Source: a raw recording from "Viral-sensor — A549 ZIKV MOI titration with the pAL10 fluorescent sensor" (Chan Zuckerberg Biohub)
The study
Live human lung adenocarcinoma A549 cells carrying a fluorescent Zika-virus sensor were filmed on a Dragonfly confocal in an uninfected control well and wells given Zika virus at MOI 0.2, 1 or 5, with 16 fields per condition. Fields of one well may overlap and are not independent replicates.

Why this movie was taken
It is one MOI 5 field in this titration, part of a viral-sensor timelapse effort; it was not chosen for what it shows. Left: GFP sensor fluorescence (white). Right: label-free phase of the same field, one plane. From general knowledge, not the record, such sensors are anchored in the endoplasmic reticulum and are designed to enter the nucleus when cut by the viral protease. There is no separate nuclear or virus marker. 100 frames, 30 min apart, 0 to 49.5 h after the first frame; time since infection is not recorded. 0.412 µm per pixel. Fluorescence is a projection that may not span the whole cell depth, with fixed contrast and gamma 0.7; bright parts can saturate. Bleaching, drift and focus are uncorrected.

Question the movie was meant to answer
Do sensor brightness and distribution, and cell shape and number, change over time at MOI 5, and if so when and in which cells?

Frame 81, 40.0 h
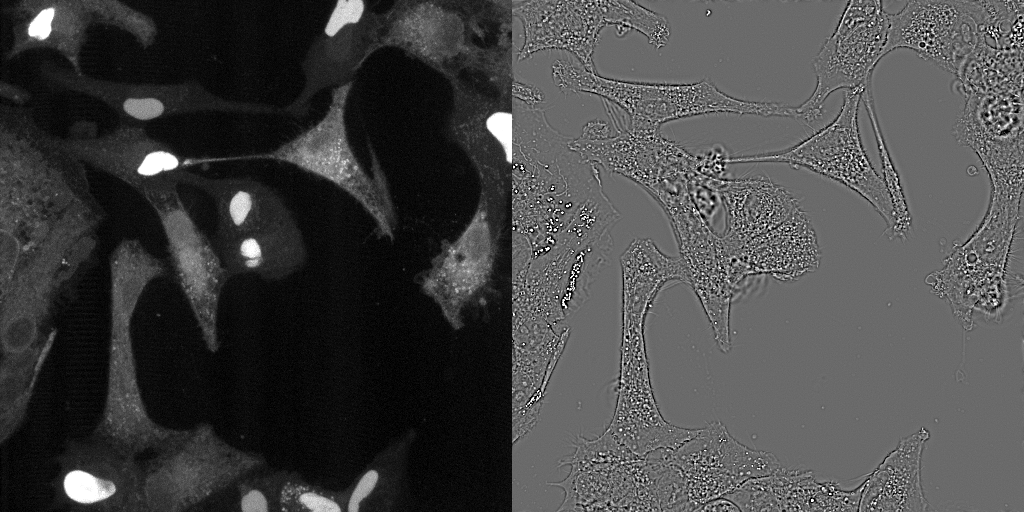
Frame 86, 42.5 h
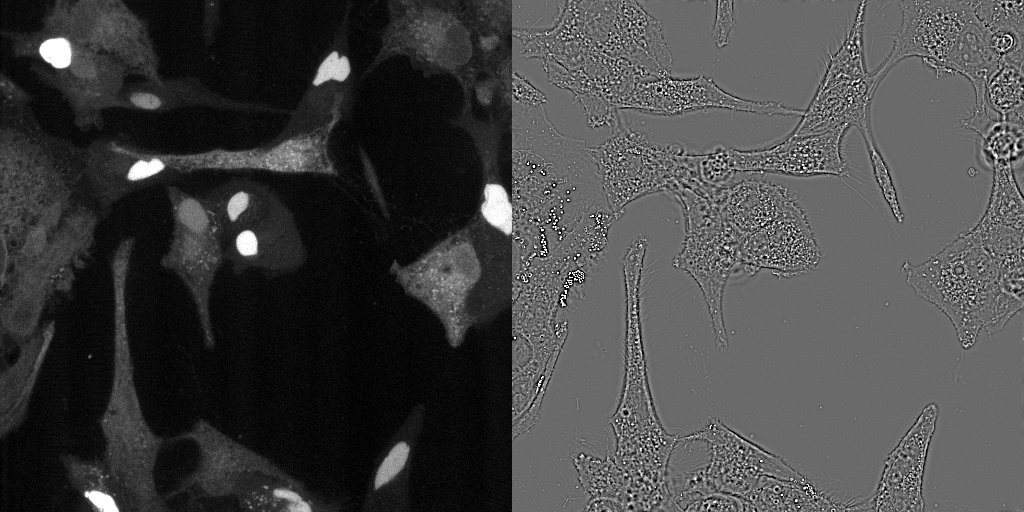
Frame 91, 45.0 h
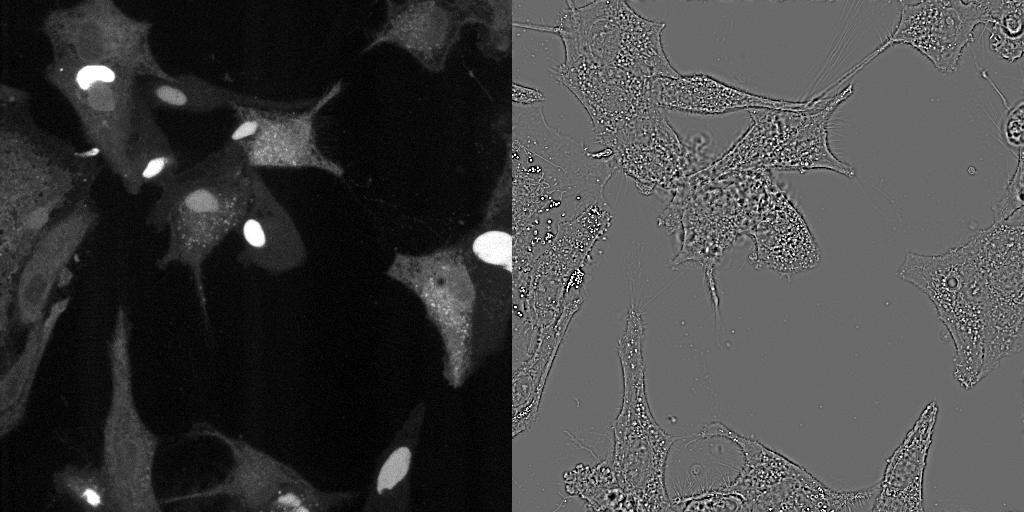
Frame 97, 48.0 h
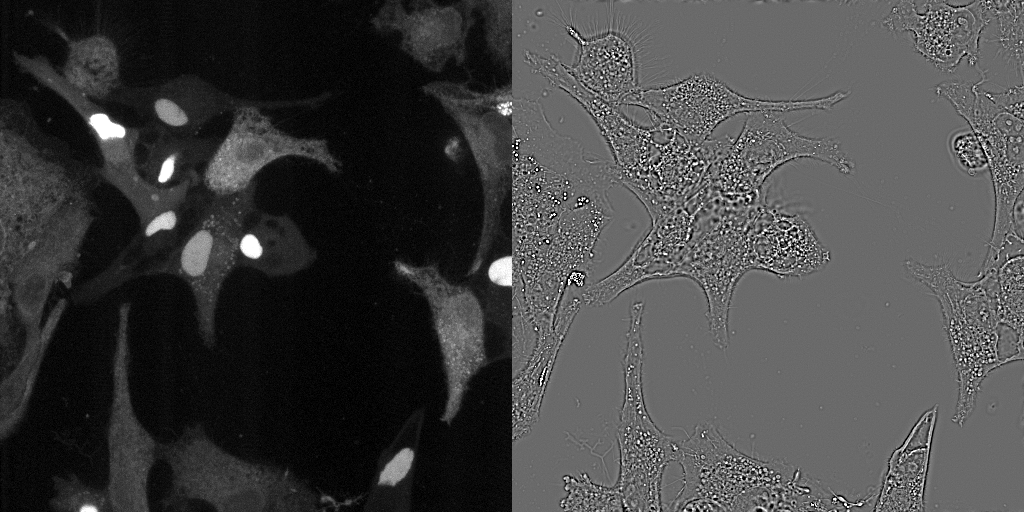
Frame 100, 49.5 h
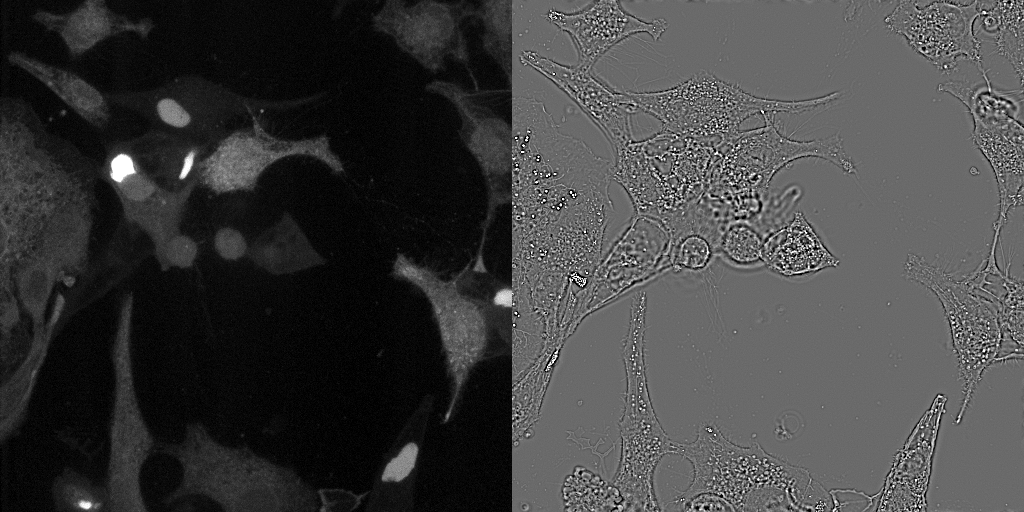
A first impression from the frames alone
Bright nucleus cups a dimmer round body, and the two travel together as if in one cell. From 42.0 h the bright nucleus lies against a dimmer, smooth, round body that still exceeds its cytoplasm. At 45.0 and 46.5 h the bright nucleus is a crescent capping that body. The pair crosses a good part of the field together to 49.5 h inside what looks like one outline. The notes do not describe it. A crescent nucleus around a round body is a known look of cell-in-cell structures. A binucleate cell or fusion product whose nuclei hold very different amounts of cleaved GFP would also be notable, because a shared cytoplasm should tend to equalise them. Two overlapping cells moving in step is the dull alternative.

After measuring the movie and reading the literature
Probable Zika factory, not swallowed cell, beside nucleus
The dim round body cupped by a bright nucleus is probably the compact compartment that Zika virus builds from the cell's own membranes beside the nucleus, rather than a swallowed cell or a second nucleus, but no stain was available to prove it.

First, what could not be tested: there is no ER, viral, DNA or membrane marker and no z-stack, so what the dim body is, and whether it causes the dent, are inferences.

The observation is real, in one cell. A saturated nucleus lies against a dimmer, smooth body in all 16 frames from 85 to 100, is a crescent around frames 89-91, and travels with it into the cluster. The body is faintly visible from about frame 67, when the cell enters the field. It covers about 83-105 µm2 and is poor in phase-visible granules. No border or halo divides the pair.

The cell-in-cell reading is not supported. A clearly bounded body beside the filled nucleus was present in 9 of 28 filled nuclei in four infected fields (main 1 of 4, two other MOI 5 fields 4 of 8 and 3 of 14, MOI 1 1 of 2), with 5 more doubtful, and in 0 of 16 control nuclei. This makes it a recurrent minority appearance. The scoring was only partly masked, control nuclei were picked by hand, and fields of well 04 may share cells. Controls also contain no cleaved sensor, which limits that comparison. In one cell of field 001002 the body becomes visible beside the nucleus over frames 48-68 and has a dark core by frames 76-80. It may have been hidden under the nucleus before.

The published biology fits. Zika gathers the endoplasmic reticulum into one compartment beside the nucleus, usually toroidal and sometimes spherical, with the nucleus typically concave and 'bean-like' next to it (PMC8699624); a live ER marker gives sizes of 50-300 µm2 (PMC10754076). An ER-anchored sensor could be dimly concentrated there while freed GFP fills the one true nucleus (inference).

Several results went against this reading or did not help. Published frequencies are about 80%, well above 9 of 28. The other three filled nuclei scored in the main movie lack a clear body. The target shows no dark core. An automatic brightness ratio did not separate clear bodies from other infected nuclei (2.39 against 2.56), and phase roughness ranges overlapped.

Projection could exaggerate contact or crescent shape, and saturation hides the nuclear edge, but neither would create a lasting unsaturated body with a matching granule-poor area in single-plane phase. I put the replication compartment at about 80% and a binucleate or fused cell at about 8%. The phenomenon is already known. What is left as new is only that it can probably be followed with this sensor in living A549 cells.

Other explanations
Binucleate or fused cell with unequal nuclei: about 8%. For: smooth, sharp, nucleus-sized, granule-poor. Against: in one cytoplasm, NLS-GFP should fill both nuclei (inference); a dim body with one bright nucleus recurs in 9 of 28; one body has a dark core; no fusion seen. Not excluded without a DNA stain.
Other juxtanuclear mass (Golgi, autophagic, collapsed ER not tied to replication): about 6%. Against: 0 of 16 controls, but that contrast is limited as above.
Cell-in-cell or engulfed corpse: about 3%. For: crescent nucleus. Against: no halo, vacuole or border, and dying cells here look rounded and vesicular in phase (supplied sheets). No membrane marker.
Two overlapping cells: about 3%. For: fluorescence is a projection, and a neighbour lies just above at frames 84-96. Against: contact kept from about frame 67 to 100, even in a thin strand at frames 97-100.
Display or processing artefact: under 1%. Saturation hides the nuclear edge, and projection could produce apparent contact and crescent shape by overlap, but not a persistent unsaturated body with its own granule-poor area in single-plane phase. Excerpting is not the cause: all frames 85-100 were viewed.

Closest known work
Nearest: PMC8699624 (opened at passages). ZIKV viroplasm in SNB19 cells, mostly immunostained. Same: one large ER compartment beside a nucleus distorted into a concave bean shape; toroidal or spherical. Differs: cell line, ER and viral markers, no protease sensor in the passages read.
PMC10754076 (opened): live ER marker in HeLa; perinuclear compartments of 50-300 µm2 in >80% of infected cells at 32 hpi. Nuclear shape not discussed in the passages read.
PMC13517270 (opened at passages): toroidal compartment adjacent to the nucleus; NS3 alone makes a mostly spherical one.
PMC9640912 and PMC12336820 (opened at passages): ER-anchored protease reporters with nuclear translocation; in the first, perinuclear ER signal rises during DENV infection.
PMC5850402 (opened at passages): ZIKV NLS-GFP reporter; no such body in the passages returned.
PMC8435300 (abstract only): ZIKV factories of deranged ER in glioblastoma cells.
Left as new: only that such a body can probably be followed with this single-colour sensor in live A549 cells.

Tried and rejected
Origin of the target body: the cell enters from the left edge around frames 66-68 with its nucleus already filled, so formation in it cannot be seen. An automated backward track in field 000001 was lost at frame 45. First tile montages gave only an impression and included false detections; replaced by the count in checks. An automatic brightness ratio failed to separate clear bodies from other infected nuclei (2.39 vs 2.56; controls 1.43). Phase roughness was lower at clear bodies (median ratio 0.75, range 0.63-1.12) than at the brightest spot of other infected (1.09) or control nuclei (0.97), but the ranges overlap and the groups were chosen by eye. The body finder missed at frame 72. Searches for ZIKV cell-in-cell in A549 found none; one abstract reports ZIKV envelope protein fusing insect cells (PMC6071280).

